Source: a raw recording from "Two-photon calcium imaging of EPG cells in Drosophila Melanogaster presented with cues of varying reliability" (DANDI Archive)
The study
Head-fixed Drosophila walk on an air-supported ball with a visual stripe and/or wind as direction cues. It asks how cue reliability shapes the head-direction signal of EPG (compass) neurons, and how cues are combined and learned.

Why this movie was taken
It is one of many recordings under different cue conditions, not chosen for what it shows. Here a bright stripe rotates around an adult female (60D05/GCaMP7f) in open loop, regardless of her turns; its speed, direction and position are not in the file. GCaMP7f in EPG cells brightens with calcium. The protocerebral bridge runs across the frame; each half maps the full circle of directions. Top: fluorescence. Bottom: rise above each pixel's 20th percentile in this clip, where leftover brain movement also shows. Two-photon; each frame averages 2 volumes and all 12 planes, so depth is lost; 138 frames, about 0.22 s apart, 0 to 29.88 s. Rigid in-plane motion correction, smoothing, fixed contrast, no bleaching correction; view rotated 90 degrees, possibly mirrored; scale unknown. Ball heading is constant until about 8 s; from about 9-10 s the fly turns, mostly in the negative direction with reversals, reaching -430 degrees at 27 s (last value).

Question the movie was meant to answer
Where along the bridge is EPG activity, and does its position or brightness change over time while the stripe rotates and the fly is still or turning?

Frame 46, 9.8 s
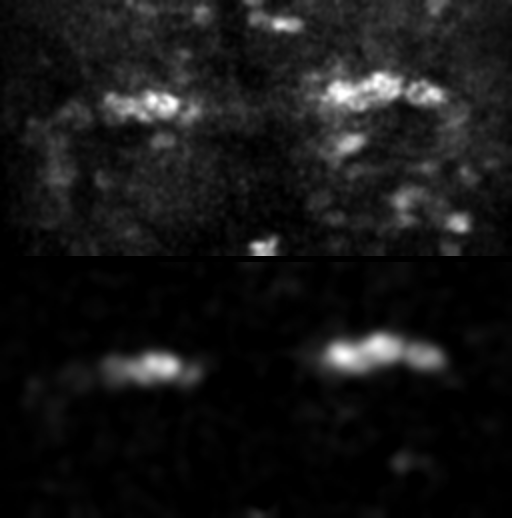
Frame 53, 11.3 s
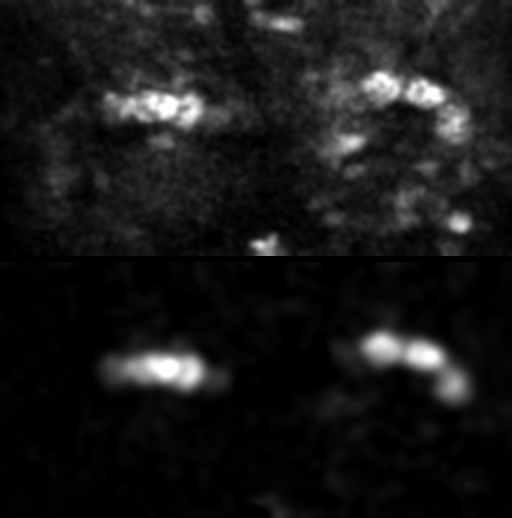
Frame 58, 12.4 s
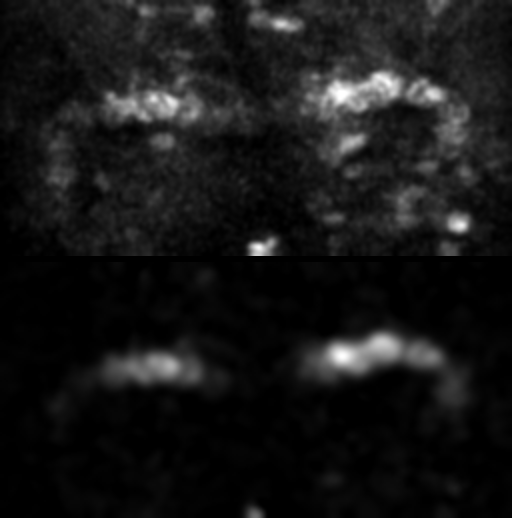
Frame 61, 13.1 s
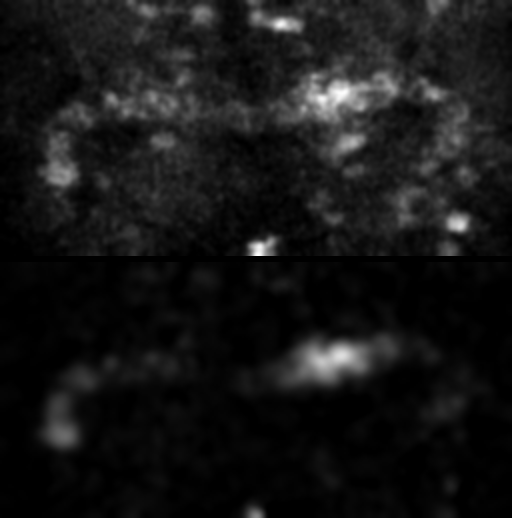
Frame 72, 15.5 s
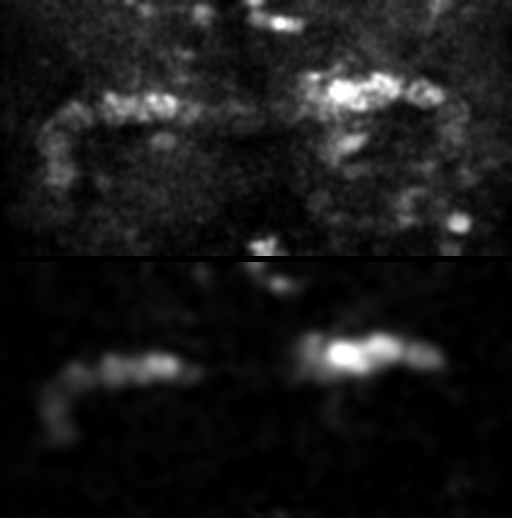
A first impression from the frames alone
A compact profile outside the bridge, set aside in the notes, is tuned to one bump position and lags it. Seen in frames: calcium in this profile is faint at 8.5 s. It rises from 13.5 s to a clear signal at 14.4-15.5 s and fades by 17 s. It rises again at 18.8-19.6 s, stays bright to 21.2 s and fades by 22.9-23.8 s. It rises a third time at 24.6-25.5 s, stays bright to 26.8 s and fades by 28-29 s. Each rise accompanies the bump's stay at the first half's outer end and beside the second half's midline. It appears to start slightly after the bridge signal and to outlast it, still glowing at 16.1, 21.8-22.0 and 27.3 s after the bump has stepped away. The edge profile seems to peak slightly later (compare 19.6 with 20.3 s, and 25.5 with 26.4 s). Inference: these are probably somata or primary neurites of individual EPG neurons, or of another 60D05 cell, with heading-like tuning. The lag could be slow somatic calcium or integration. If so, bump position has a readout away from the bridge axons, and the tuning of one cell may be followed directly. The later visits look stronger than the first, as if the response builds up.

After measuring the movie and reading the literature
Likely compass cell bodies echo heading, but late
In 3 of 5 flies, small bright bodies outside the fly's compass structure, probably cell bodies of its compass neurons, brightened for particular directions in a smeared copy that trailed the compass signal by a few tenths of a second and took roughly a second to fade.

The main tests of cause could not be run: the cells were not traced, planes cannot be separated here, and no second indicator exists. What follows is therefore firm on what is seen and cautious on why.

The fly's compass neurons (EPG cells) carry a bump of activity along the protocerebral bridge. Just outside it, near the midline, a compact body and a neighbour at the image edge glow when the bump sits at the outer left and inner right of the bridge. This happened on 3 of 3 strong visits. The body reached half-height 0.2-0.5 s after the outer bridge and fell 0.6-0.9 s after it. Passing bridge activity through a leaky integrator explains 97% of its variance, against 83% unfiltered and 92% with the best delay; 17 of 18 bridge regions needed almost no such filter.

Movement and stray light are unlikely. Landmark displacement hardly follows the body and its surround barely changes. Its measured centre does shift with brightness, and some bright bodies share its slow drift, so axial movement is excluded only indirectly.

In a second recording of the same fly the bump cycles about every 2 s rather than 6 s. The lag shrinks from about 0.75 to 0.25 s and, in pixels little affected by saturation, modulation falls about twofold. A leaky integrator does both; a fixed delay does neither. Fits carried between recordings favour a time constant near 0.6 s, though a delay comes close in some, and the edge body does not separate the two in the second recording. The estimate therefore spans about 0.5-1.3 s.

Other flies: clear in fly 66 (0.9 s), moderate in fly 65 (two bodies, 0.8-0.9 s), inconclusive in flies 30 and 29. That makes 3 of 5 flies, from bodies chosen because they were visibly active.

The likely reading is EPG cell bodies with slow calcium; driver, shape and place fit. Averaging twelve planes may merge cells, but averaging in time affects bridge and body alike and cannot create the lag. Slow clearance, the indicator and true integration cannot be told apart. The first reader's build-up and later-edge claims do not hold generally.

The source paper measured only a mask around the bridge. Prolonged calcium in fly Kenyon cell bodies is the nearest result opened, and slower somatic decay is expected. What is left as new is the heading case. Shared tuning among nearby bodies, in 2 flies, is an untested lead.

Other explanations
1. Another 60D05-positive neuron near the bridge driven by EPG cells (about 15%). For: no tracing; other central-complex cells have somata here. Against: the driver is described as labelling EPG cells.
2. A fixed delay, or a cell tuned to a slightly later heading, without slow kinetics (about 8%). For: delay does nearly as well in some fits. Against: in fly 63 the lag in seconds and the modulation both shrink at the faster cycle.
3. Brain movement or focus change (about 4%). For: S1 centroid r -0.78. Against: landmark displacement r -0.05 to 0.22; S1 and its lobe brighten together. No calcium-insensitive channel exists, so axial movement is excluded only indirectly.
4. Scattered bridge light (about 3%). Against: annulus barely changes, and scatter carries no lag.
5. Projection, averaging or excerpting. Averaging two volumes (0.22 s) smooths bridge and profile equally and cannot make one lag. Plane-to-plane timing within a volume is at most about 0.11 s (9.18 volumes/s), less than the half-fall lags. Averaging 12 planes can merge several cells and so broaden or shift tuning: not excluded. Traces came from fluorescence, not the baseline-subtracted panel. A 30 s excerpt with three strong visits cannot establish build-up.
Within the favoured reading, slow somatic clearance, slow indicator and true cellular integration cannot be told apart.

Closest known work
Nearest: PMC5960692 (opened): Kenyon cell somata in Drosophila show prolonged odour calcium outlasting the stimulus, more often than their dendrites. Same: fly somatic calcium outlasts neuropil while keeping tuning. Differs: Kenyon cells, odour, seconds-long, read as memory. Left as new: the same kind of slow, tuned signal beside the heading bump, with a time constant, in 3 of 5 flies.
PMC6664352 (opened): review; larger somatic volume should slow calcium decay (about 150% of the proximal dendrite). Same mechanism, mammalian, far faster.
PMC5440168 (opened): somatic recordings and neuropil imaging of P-EN cells, with a warning on compartments. Passages read concern P-EN, not EPG somatic calcium.
PMC10881393 (opened): whole-cell PFL3/PEG recordings; no EPG somatic calcium in the passages read.
PMC12724720 (opened): EPG imaging; no EPG somatic calcium in the passages read; EL somata also lie near the bridge.
PMC9477501 (opened): central-complex clusters correspond to DM1-DM4 lineages.
PMC12321575 (opened): source; bridge only.
PMC4407839: not in the open collection, driver anatomy unchecked.

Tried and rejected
Build-up over visits: not shared by the edge profile. Edge later than S1: not reproduced in rec_15982046. Threefold modulation drop: withdrawn, as it rests on saturated S1 core pixels; about twofold elsewhere (flank still 18% saturated in rec_15982046; lobe and edge saturation there not measured). Motion and scattered light: not supported. Fly 66 r: tuned, but tau unstable (1-3 s). Control profile bl213 in fly 66: R2 0.14, inside its null. Several off-bridge profiles are barely explained by the bridge: n367 0.23, bl157 0.17, fly 65 belowR 0.31 and m218,177 0.28, fly 30 cone 0.38. Bridge controls are noisy in fly 30 (tau up to 2.5 s), and one of 13 in fly 65 gave 3.0 s. One script failed and was rerun.

